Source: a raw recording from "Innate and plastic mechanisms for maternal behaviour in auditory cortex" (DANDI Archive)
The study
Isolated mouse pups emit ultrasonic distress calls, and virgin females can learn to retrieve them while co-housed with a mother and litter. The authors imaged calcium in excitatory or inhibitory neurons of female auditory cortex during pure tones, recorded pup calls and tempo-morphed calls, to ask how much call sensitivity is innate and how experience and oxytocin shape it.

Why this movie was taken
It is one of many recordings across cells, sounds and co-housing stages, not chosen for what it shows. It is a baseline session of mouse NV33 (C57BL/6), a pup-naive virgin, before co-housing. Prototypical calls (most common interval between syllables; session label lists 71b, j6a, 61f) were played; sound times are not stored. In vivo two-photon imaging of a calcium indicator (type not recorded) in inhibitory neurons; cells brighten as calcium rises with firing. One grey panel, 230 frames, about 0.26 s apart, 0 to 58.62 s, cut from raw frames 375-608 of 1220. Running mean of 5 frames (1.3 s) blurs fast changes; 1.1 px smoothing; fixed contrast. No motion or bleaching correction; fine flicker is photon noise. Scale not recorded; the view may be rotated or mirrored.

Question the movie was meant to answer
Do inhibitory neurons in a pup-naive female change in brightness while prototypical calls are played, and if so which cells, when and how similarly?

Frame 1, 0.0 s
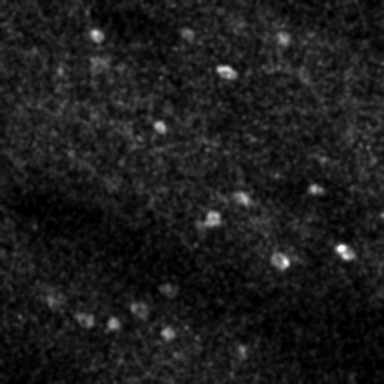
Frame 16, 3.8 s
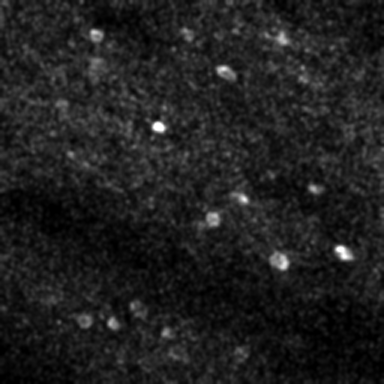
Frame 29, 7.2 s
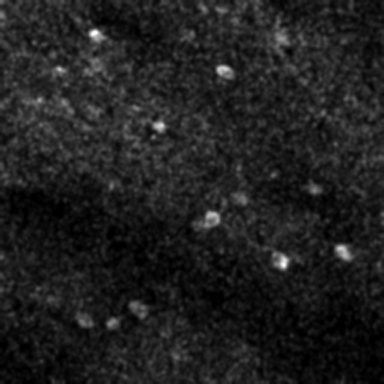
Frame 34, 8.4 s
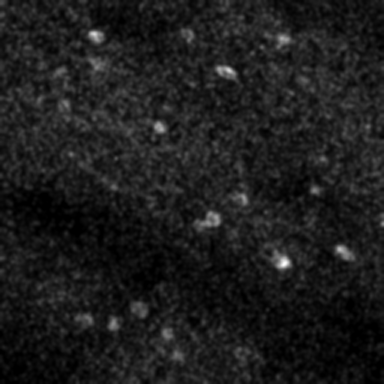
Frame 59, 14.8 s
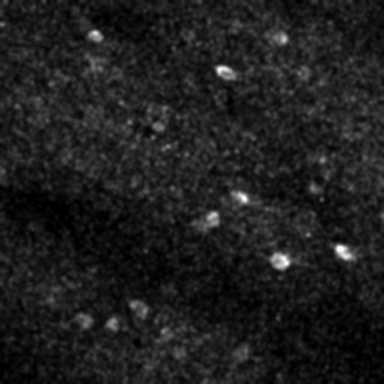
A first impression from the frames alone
Compact interneuron brightens in separate bouts at more than one tissue position, so depth alone explains them poorly. Seen: a tight, small cell body is very bright at about 3.3-4.9, 28.4-28.9, 48.4 and 58.6 s, and almost lost in the haze near 21.8, 33-35 and 50.7-54.8 s. New argument beyond the notes: the tissue was not in one state at these peaks. Compared by eye, the compact and upper-middle cells sit a pixel or two further left at 28.4 and 48.4 s than at 3.8 and 58.6 s. The faint bottom cells are clear at 28.4 s but essentially absent at 48.4 s. Inference: one favourable slice should give one recurring field pattern, and it does not, so bouts of spikes fit better. Established: calcium indicators rise with spiking and decay slowly. The link to pup calls remains unknown.

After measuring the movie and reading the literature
An inhibitory neuron flares at some inferred call times
One small inhibitory neuron brightens about four-fold in separate bouts, and across two recordings of the same mouse 7 of its 8 bouts fall on a 10-second beat that is probably, but not provably, the rhythm of sound playback.

What could not be tested comes first: there is no sound log, no activity-independent marker, and only a smoothed excerpt. Cause is therefore inferred.

Seen: one small interneuron flares in four bouts, at 4.1, 28.7, 48.6 and 58.6 s, roughly four-fold above its troughs. Display clipping lowers the peaks and the 1.3 s average stretches them; neither could create them.

The first reader said the bouts occur at different tissue positions. They do, by about one displayed pixel. Regression is the better test: lateral position explains 5% of the trace, below chance, and the lower cells add nothing beyond chance. The test catches a motion-driven trace but misses a 25% share. The lower-cell argument is weaker: only three of six dim clearly at 48.4 s, and two of those peak on their own. And texture close to the cell does recur at bouts. That link is strong within 30 px and absent far away, which suits the cell's processes or nearby neuropil more than a whole-field focus shift. Still, with every nuisance removed, the residual bouts shrink, and the last nearly disappears in wider rings. A focus contribution remains possible.

Sound times can be partly inferred. Brightness follows a 39-40 frame period in 6 of 6 movies; predicted from the other five, each movie's phase agrees within 3 frames. Movement does not follow it consistently, and dark regions mostly do not, except in other6. I infer this is playback, at about 10.2 s. In this clip alone other periods fit as well.

The cell reappears in the one other movie of this field, after co-housing began, and flares again. Over both, 7 of 8 bouts fall on the beat, while only 7 of 12 beats carry a bout. Joint shift p is 0.004 with a template from other fields, though a simpler score is marginal and the cell was preselected among 17. So: probable, unreliable sound-linked activity, plus at least one off-beat bout. Arousal or spontaneous firing remains a real rival.

A faint distant cell correlates with it, r 0.75, best of 136 pairs here, but only seventh and not family-wise significant in the second session.

The nearest paper opened describes sparse, idiosyncratic auditory cortex responses including pup calls. The source could not be opened; its abstract covers inhibitory call responses as a class. One unreliable interneuron in one mouse is ordinary. The useful remainder is the inferred playback rhythm, which would let the full recordings be tested.

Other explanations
1. Focal-plane shift, about 10% as main cause. For: near texture recurs at bouts beyond brightness; bottom cell b3 ranks 1 of 40 on the beat in both recordings. When texture, brightness, motion and bottom cells are all removed, residuals fall to 149-235 (16-30 px ring; residual SD 107), and with wider rings the 58.6 s residual is only 82-84, inside one SD. These regressors also carry real local activity, so this test is over-strict. Against: the texture link fades with distance and is absent far away, which fits the cell's own processes or nearby neuropil better than a shift of the whole field; b1 and b2 do not follow; bouts recur in a second session. A paper I opened says ~10 um somata are little affected by few-micron shifts.
2. Sound-evoked movement, about 4%: motion after the beat is not consistently raised, ranks 6, 39, 38, 13, 18, 37 of 40 in six movies.
3. Local background leaking into the cell, under 3%: the ring is subtracted; peak about 1100 over background 143-192 at bouts and troughs alike.
4. Arousal or spontaneous activity without sound link, about 20-25%: the 4.1 s bout is off-beat, 5 of 12 beats carry none, and the correlation with cell T survives removal of the mean beat profile (0.72).
5. Beat is an acquisition artefact (joined files, laser or detector steps): disfavoured because it is very uneven between trials and because the darkest 5% rises 0.8-5.0% against 8.3-16.8% in the bright half in 5 of 6 movies. Against me: in other6 the dark area rises 21.6% v 27.3%, and on the last two beats of this clip it rises 5.1% and 10.9% v 5.2% and 20.8%. Not fully excluded.
6. Processing: a 5-frame mean (3 or 7 elsewhere) stretches events and clipping flattens peaks, but neither can create four-fold bouts or a 40-frame period. The excerpt cuts the 58.6 s bout and gives only 6 beats.

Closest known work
NEAREST OPENED: PMC5830453 (passages): auditory cortex of naive mice and mothers, pup calls; describes A1 responses as sparse and idiosyncratic, heterogeneous even within molecular types. Same: uneven call responses. Differs: Fos-tagged cells, electrophysiology, not interneuron imaging.
PMC6557841 (passages): imaged PV, VIP and SST cells in V1; strong synchrony in some types. Same: correlated interneurons. Differs: area, identified types.
PMC7318612 (passages): z-motion artefacts; somata little affected, boutons strongly. Bears on rival 1.
PMC8387235 (passages): virgin auditory cortex pup-call responses rise during co-housing; units and photometry.
PMC10345144 (opened, no match to search words).
PMC7677212 (source): not openable.
LEFT AS NEW: only the playback rhythm inferred from these deposited movies, and this one cell's bouts on it.

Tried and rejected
Predicting the cell from the other cells without T: R2 0.53, inside null 95% 0.55, cross-validated -0.58. Bottom cells as depth gauge: b4 and b5 peak independently. 'Every call drives it': 5 of 12 beats have no bout. Lag between C and T: best at 1 frame, not interpretable under a 5-frame mean. Field-mean brightness alone relates to the cell (in-sample R2 0.17, above null 0.07) but does not predict it cross-validated (-0.03). The -356 value in a check is the tail of the off-beat bout. Earlier remark that bright, variable cells occur in all 5 other movies: dropped, noise not controlled.

